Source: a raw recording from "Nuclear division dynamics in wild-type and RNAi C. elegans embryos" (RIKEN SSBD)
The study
A collection of 3D time-lapse DIC recordings of early C. elegans embryos, either wild type or with one gene silenced by RNAi, made to measure nuclear division dynamics.

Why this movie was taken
It is one of several wild-type (N2) recordings in the collection, filmed alongside embryos with single genes silenced; no gene is silenced here and no treatment is given. It was not chosen for what it shows and may be uneventful. Imaging is label-free DIC, so there are no fluorescent markers and grey levels do not report any molecule. The six panels are six focal planes of the same embryo, 3.5 µm apart, in reading order (left to right, top row then bottom row), so a nucleus can pass from one panel to the next. Scale 0.158 µm per pixel. There are 180 frames, 40 s apart, from 0 to 119.3 min; time zero is the start of recording, and time since fertilisation is not recorded. Anterior is not marked. Each frame was shrunk and divided by its median brightness, so overall brightness changes over time cannot be read. 24 frames are missing from this copy and appear black; these are gaps in the file, not events in the embryo. Depths between the planes are not shown.

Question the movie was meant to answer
When and where do nuclei divide in a wild-type early embryo, and how do their number and position change over the recording?

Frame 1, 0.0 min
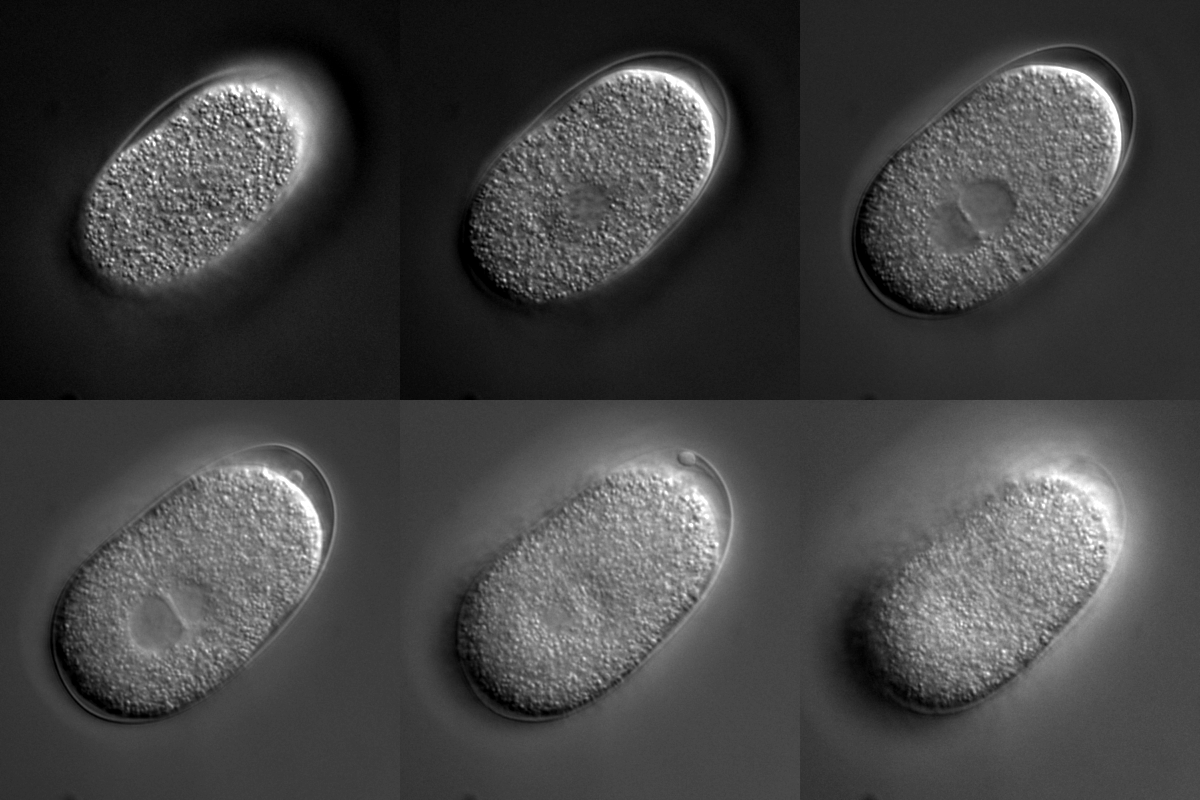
This is a one-cell *C. elegans* embryo, a fertilised egg inside its eggshell, caught with its maternal and paternal pronuclei pressed together before the first mitosis. Yolk granules and other organelles give the cytoplasm its rough DIC texture. The pronuclei exclude them, so they appear as two smooth discs with a sharp boundary between them, one best focused in the third plane and the other in the fourth. No cleavage furrow divides the cell.

A small round body between the egg and the shell is probably a polar body. Polar bodies usually mark the anterior end, and the pronuclei lie somewhat toward the opposite end, as expected because the maternal pronucleus normally migrates to meet the paternal one in the posterior half. I therefore take the end far from this body as the probable posterior.

In other wild-type embryos, sperm-derived centrosomes and dynein-driven microtubule forces then centre and rotate the paired pronuclei, their envelopes break down, and PAR polarity shifts the spindle posteriorly, producing a larger AB and a smaller P1 that divide asynchronously. With no gene silenced, this recording supplies the normal timing and positions of nuclear division for comparison with RNAi embryos. Starting at pronuclear meeting, it should include the first division.

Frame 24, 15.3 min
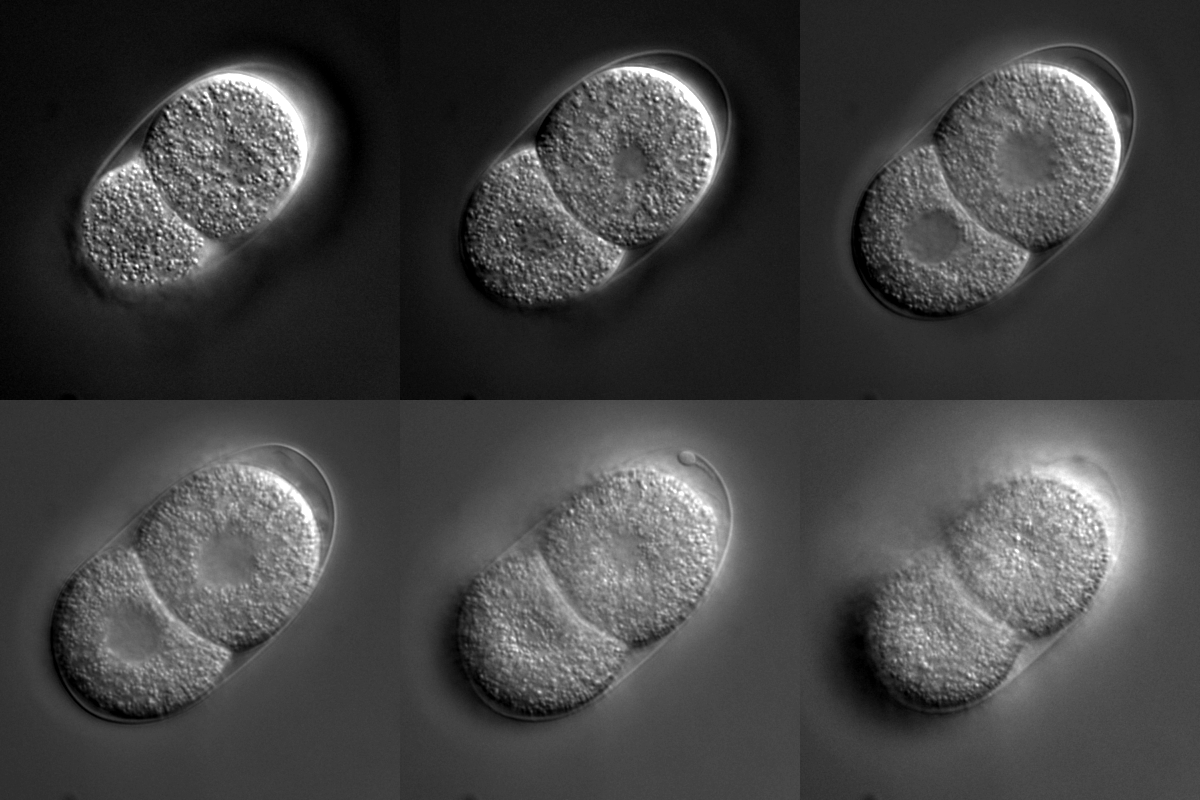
The zygote has completed its first mitosis and divided unequally into AB and P1. By 2.7 min the pronuclei have lost their crisp outlines and paired appearance, consistent with envelope breakdown and spindle assembly. A furrow cuts in by 5.3 min and a boundary separates two cells by 8.0 min. The larger cell lies on the polar-body side, supporting my earlier axis: a posteriorly displaced spindle, set by PAR polarity, would place the actomyosin furrow off-centre.

Each daughter has re-formed a nucleus by 10.0 min. AB's starts near the new boundary and then moves to its cell centre, while P1's starts farther back and shifts slightly forward, probably pulled by centrosomal microtubules. Both nuclei enlarge, as expected from import and chromatin decondensation during interphase.

By 15.3 min AB has rounded and bulges into P1, and its nuclear edge is softer. AB is probably approaching mitosis first, but neither cell has visibly divided.

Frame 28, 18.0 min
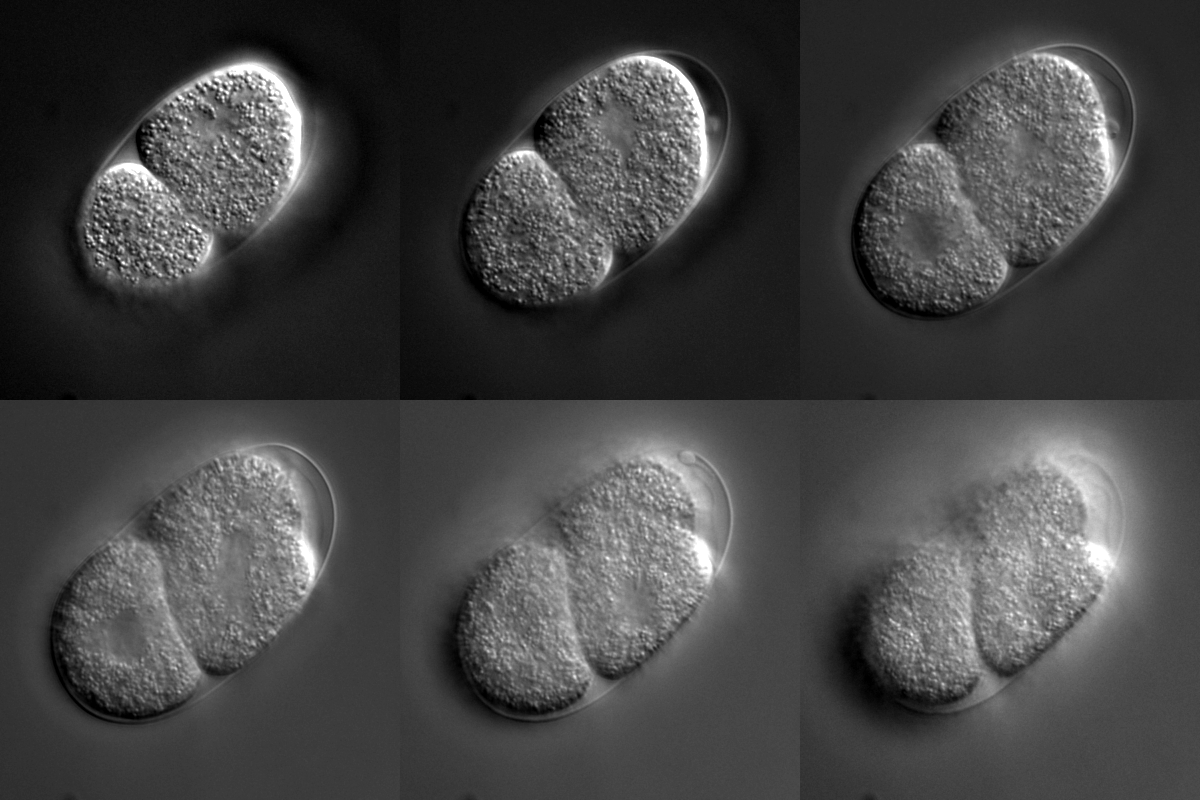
AB is now in mitosis and beginning cytokinesis, while P1 follows behind. AB's round nuclear area shrinks and loses its edge by 16.0-16.7 min, consistent with envelope breakdown. By 17.3 min yolk-free patches, probably the centrosomal regions of the spindle, lie on opposite sides of AB: one in the first two planes, the other in the fifth. The spindle is therefore roughly transverse to the long axis but tilted through depth.

Between 17.3 and 18.0 min AB abruptly stretches along this axis, as expected in anaphase, and skews its boundary with P1. A furrow notches AB's anterior free surface in the deeper-numbered planes, with no matching notch against P1. It is incomplete, so the embryo still has two cells.

P1's nucleus stays distinct until about 17.3 min, then becomes smaller and ragged, probably starting envelope breakdown. In other wild-type embryos, AB's lead reflects PAR-dependent enrichment of mitotic activators such as PLK-1, plus stronger checkpoint delay in P1.

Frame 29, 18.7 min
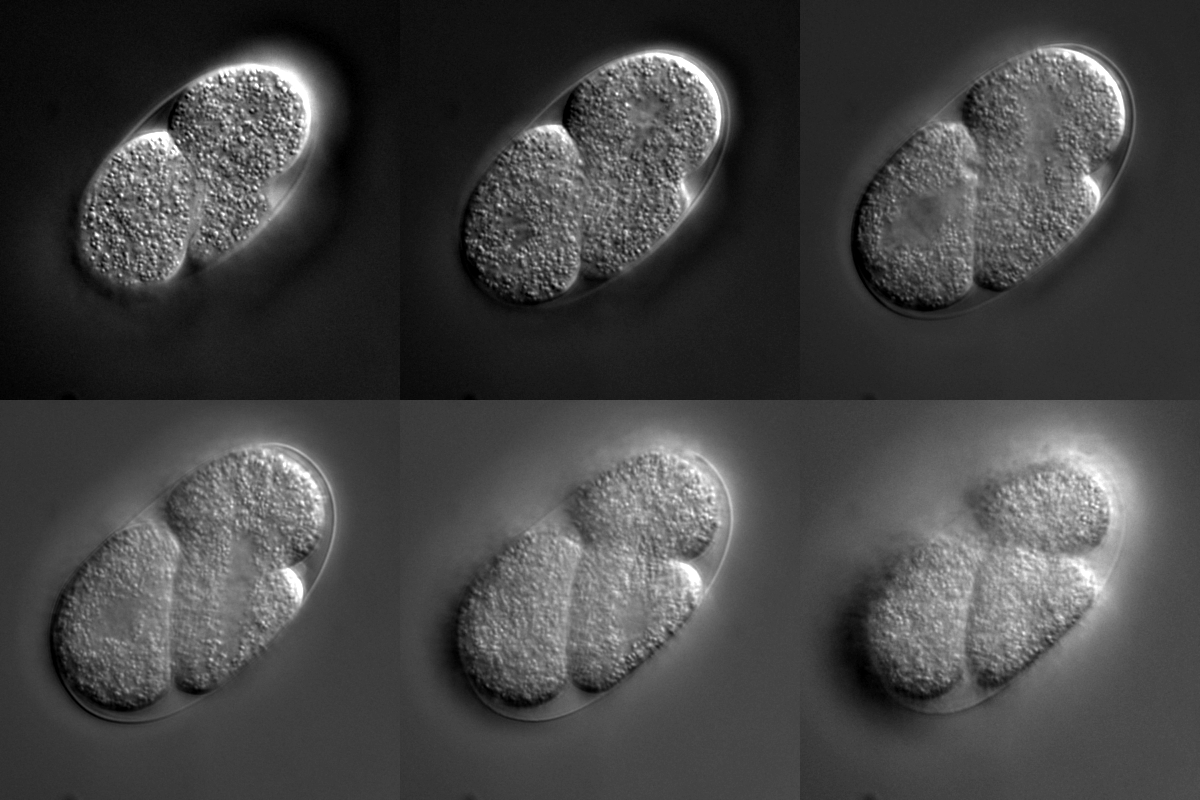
AB is driving its furrow inward and its two halves are skewing within the eggshell, although cytokinesis is still incomplete. The anterior notch has deepened and now appears in shallower planes too. In the sixth plane a boundary runs from it to P1, while granular cytoplasm still joins the halves in the third and fourth. The actomyosin ring is therefore probably closing asymmetrically, ahead on the deep side.

The elongating spindle probably drives the skew: the rigid shell leaves too little width for AB to stretch straight across, so one half shifts anteriorly and the other slides back along P1. The AB-P1 boundary swings markedly within 40 s, and P1 becomes longer along it. The forward half is prospective ABa and the rearward half ABp, which would place the future dorsal side on ABp's flank.

P1's nucleus has given way to an irregular clear area, supporting envelope breakdown and early spindle assembly, but P1 has no furrow.

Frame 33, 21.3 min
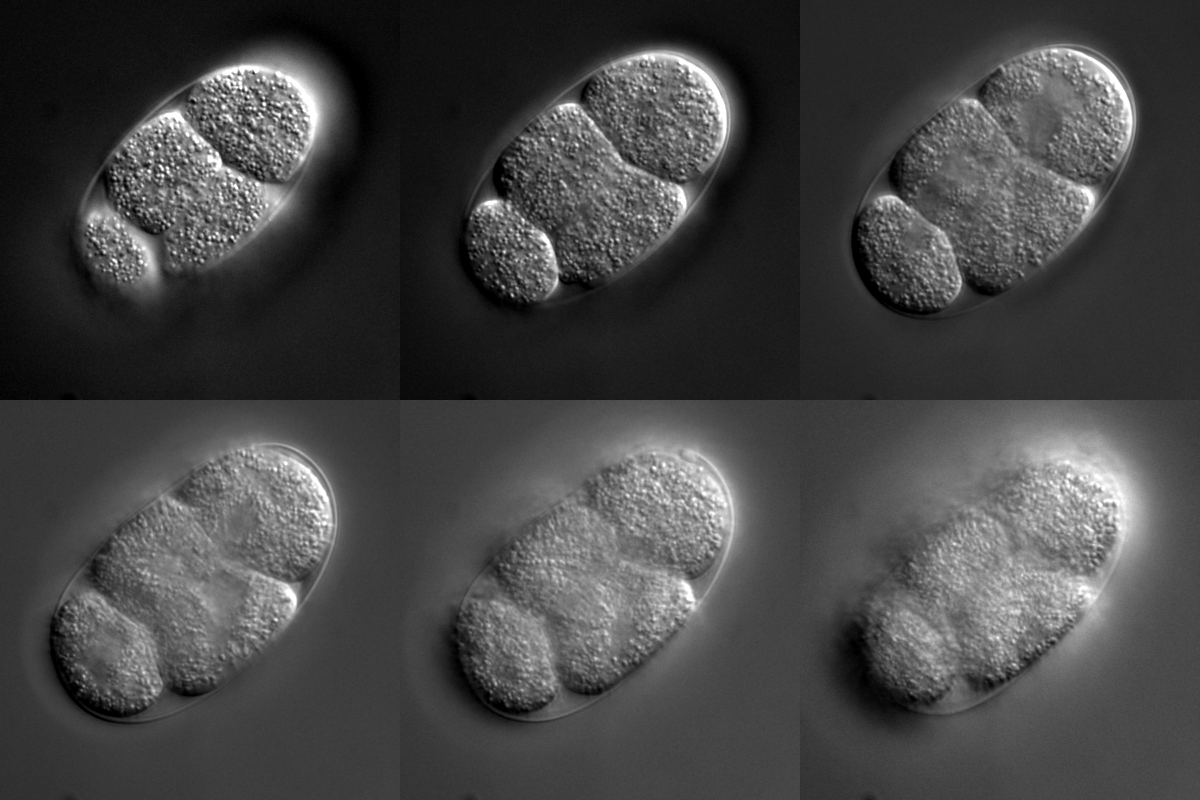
The embryo has completed its second round of division and reached the four-cell stage. AB's furrow spans the first two planes by 19.3 min, separating ABa from ABp. P1 lengthens, then furrows abruptly between 20.0 and 20.7 min, about 2.7 min after AB's furrow appeared. Its notch opens on ABp's side and is most complete in the deeper planes. By 21.3 min a small P2 is separated from the larger EMS, consistent with a PAR-dependent, posteriorly displaced spindle.

As P1 divides, EMS moves forward against ABa while ABp slides back toward P2, probably because spindle elongation pushes the cells past one another inside the rigid shell. This diamond supports dorsal on ABp's flank and ventral on EMS's. Their mutual boundary is faint, probably because it is tilted, not because they fused.

ABa already has a smooth, re-forming nucleus in the middle planes; P2's clear area is less defined. In other embryos, P2's contacts now let it signal ABp through Notch and EMS through Wnt.

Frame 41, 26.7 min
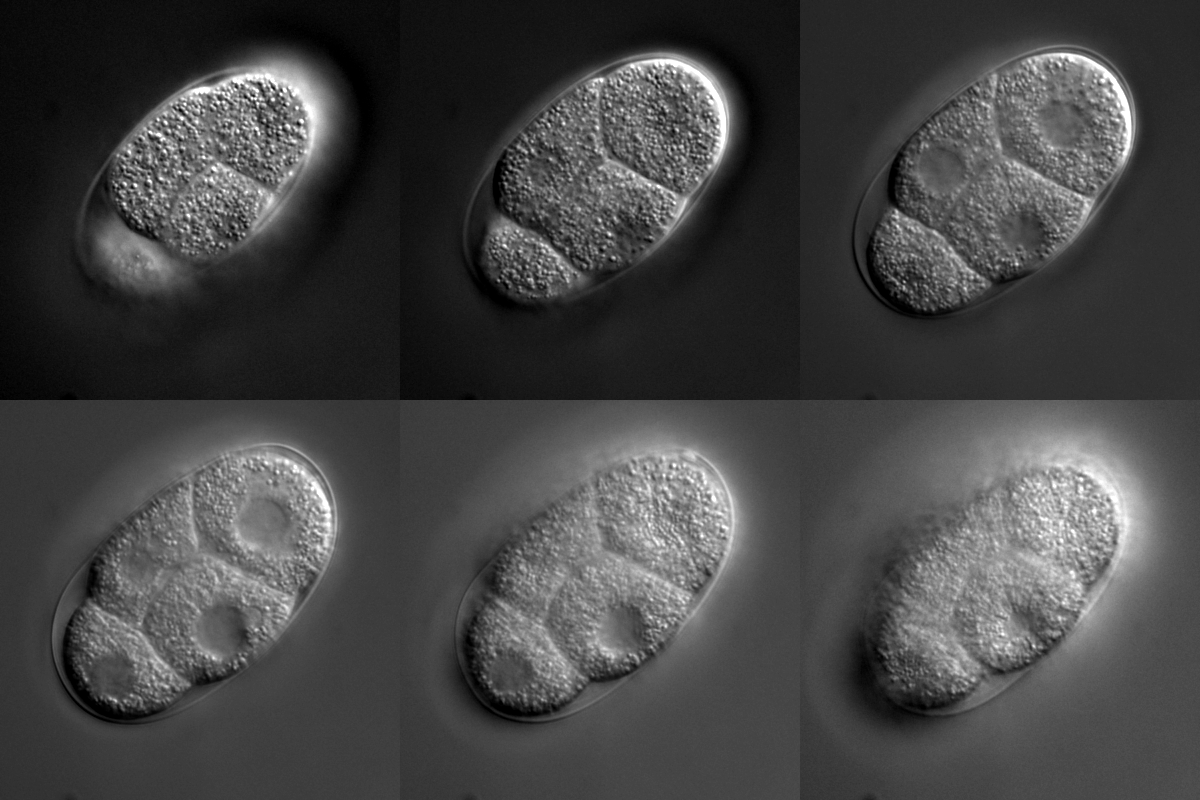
The four-cell embryo is in interphase, rebuilding its nuclei while its cells settle against one another. ABa's nucleus is already distinct by 22.0 min, keeping the lead set by AB's earlier division. ABp's and EMS's are both recognisable by about 23.3 min, too close together to show a lead for ABp, and P2's is clear last, by about 24.0-24.7 min. All four nuclei gain sharper edges, as expected from import and chromatin decondensation, and no cell has re-entered mitosis. EMS's nucleus is best seen in the third plane, ABp's in the fourth and fifth, and P2's in the fourth and fifth, so the diamond is tilted through depth.

The cells also compact. The clefts of 21.3 min narrow, and the ABp-EMS boundary becomes visible, confirming two separate cells. P2 changes from an oval to a wedge pressed against ABp and EMS, leaving more space at the posterior shell. Relaxing cortical tension after cytokinesis and cadherin-based adhesion probably drive this, broadening contacts that P2 could use for signalling.

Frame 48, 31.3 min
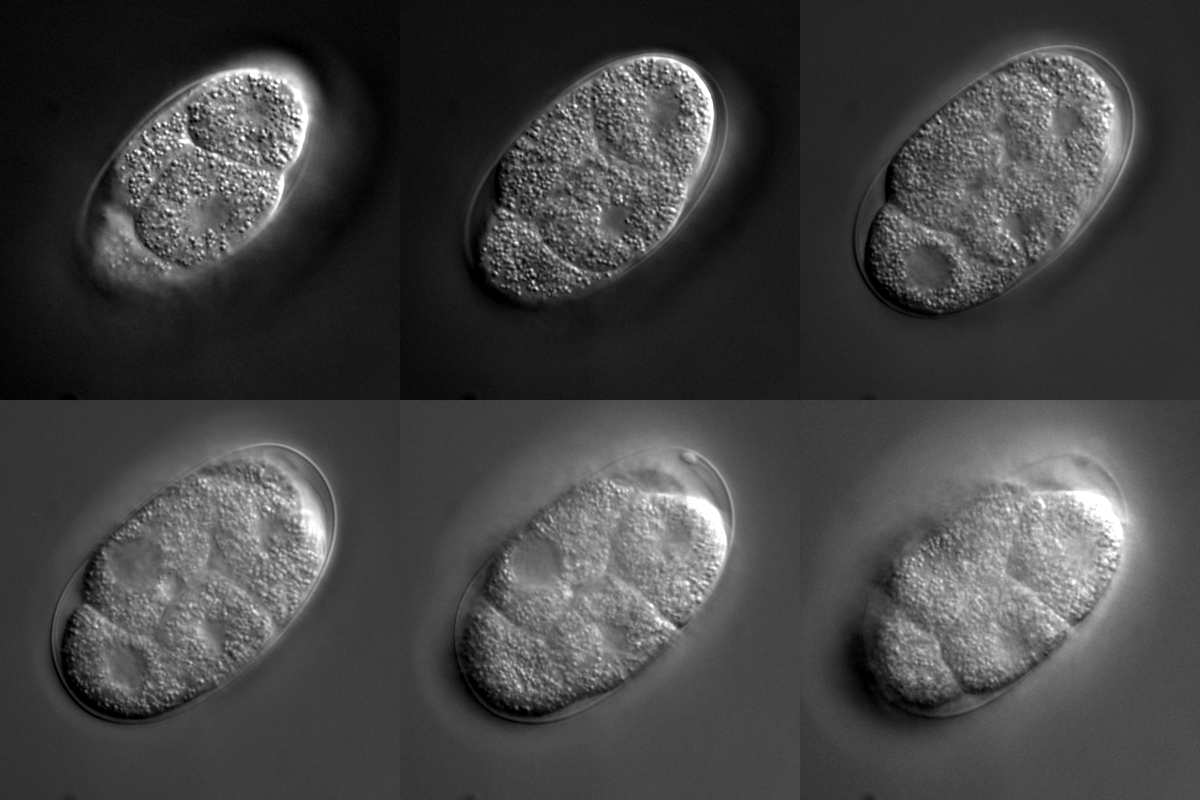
The two AB daughters have entered mitosis together, ahead of P1's daughters. ABa and ABp lose their crisp nuclei in step, becoming ragged by 29.3-30.0 min, while EMS's and P2's stay smooth. In other wild-type embryos ABa and ABp likewise divide almost synchronously, with EMS and then P2 following, so the division order supports placing ABp on the dorsal flank and EMS on the ventral one.

Between 30.0 and 31.3 min both AB daughters abruptly expand into the shallowest plane. Their yolk-poor patches now recur at several depths, as expected for anaphase spindles lying roughly left-right, here mostly along the viewing axis. The cleavage planes would then lie nearly parallel to the focal planes, so I cannot tell whether cytokinesis is complete.

This stretching probably displaces neighbours within the shell. EMS's nucleus shifts from the third plane into the fourth and fifth, P2's becomes shallower, and a gap opens anterior to ABa in deeper planes. EMS and P2 remain undivided.

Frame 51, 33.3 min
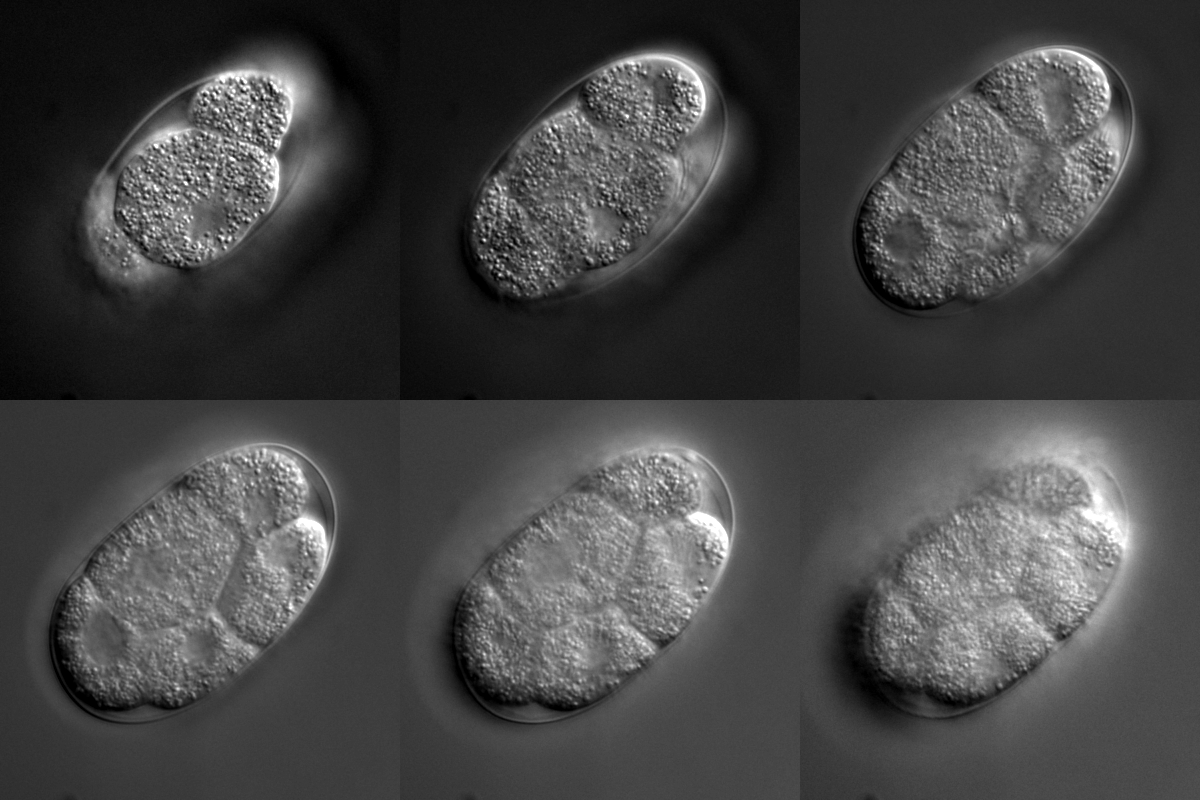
The two AB daughters have cleaved, making what is probably a six-cell embryo, and their daughters are skewing along the body axis. ABa's furrow notches the free surface by 32.0 min, and a boundary separates its daughters in the third and fourth planes by 32.7-33.3 min. Its first-plane daughter slides into the gap at the anterior tip, while its sister lies farther back on the dorsal side. ABp's first-plane daughter spreads over EMS, which leaves that plane, while the other stays near P2; their shared boundary is not clearly resolved.

This matches the chiral skew of other wild-type embryos, where counter-rotating actomyosin flows during AB-lineage cytokinesis reorient ABa and ABp (PMC7394549) and the left daughters end up farther forward. If the first plane is nearest the viewer and the image is not mirrored, those cells are ABal and ABpl, which agrees with dorsal on ABp's flank.

EMS's nucleus loses its sharp edge between 32.0 and 33.3 min, probably as its envelope breaks down. P2's remains distinct, preserving the EMS-then-P2 order.

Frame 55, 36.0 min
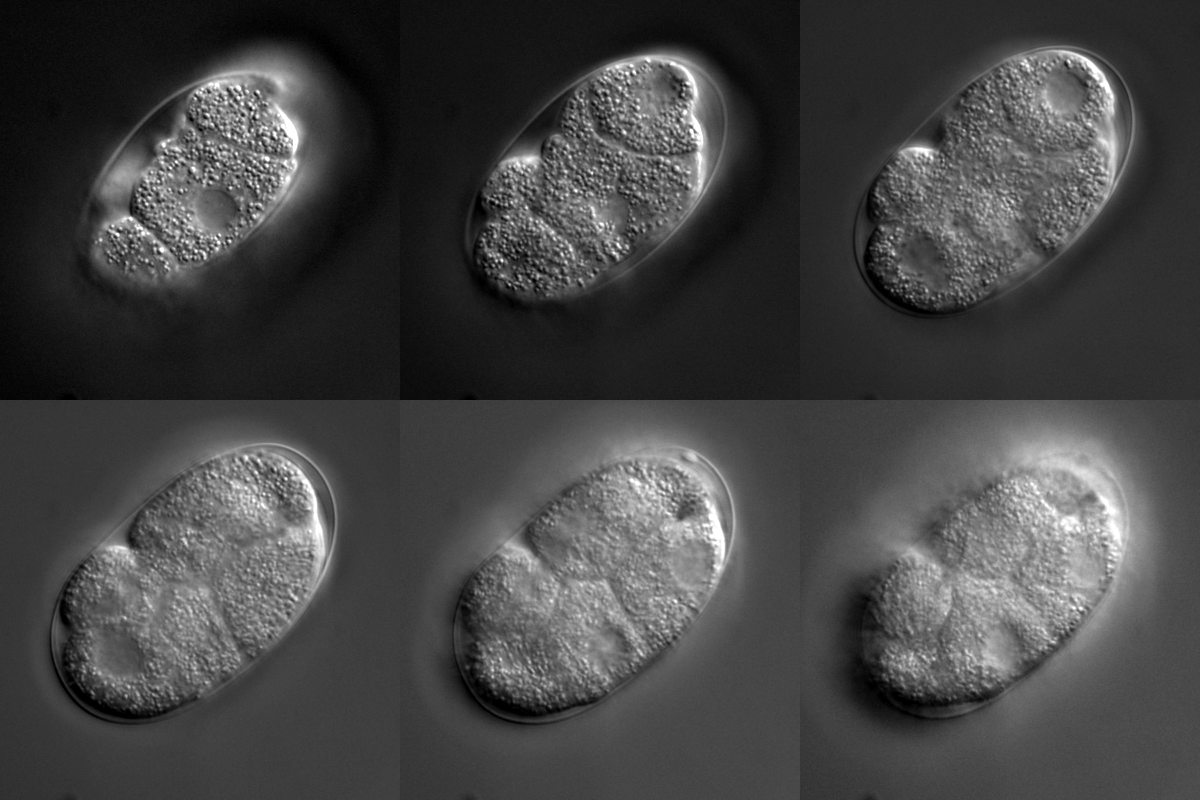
EMS has divided along the body axis, taking the embryo from six cells to probably seven. Its ventral outline is still smooth at 34.7 min. By 35.3 min a furrow indents it midway, and by 36.0 min a deep cleft and an inward boundary in the deeper planes separate an anterior daughter, probably MS, from a posterior one, probably E, beside P2. This follows ABa's first visible furrow by about 3.3 min. Spindle elongation within the shell probably drives the neighbouring cells' concurrent displacement. In other wild-type embryos, Wnt and SRC-1 signalling from P2 aligns the EMS spindle, and Wnt signalling helps give E its endoderm fate; neither is visible here.

The AB daughters meanwhile return to interphase. ABpl's nucleus becomes round and sharp in the first plane and ABal's in the third, while their shared boundary becomes clearer. ABar and ABpr show less distinct clear areas in deeper planes. P2 keeps a smooth nucleus and remains undivided, supporting the expected AB-EMS-P2 order.

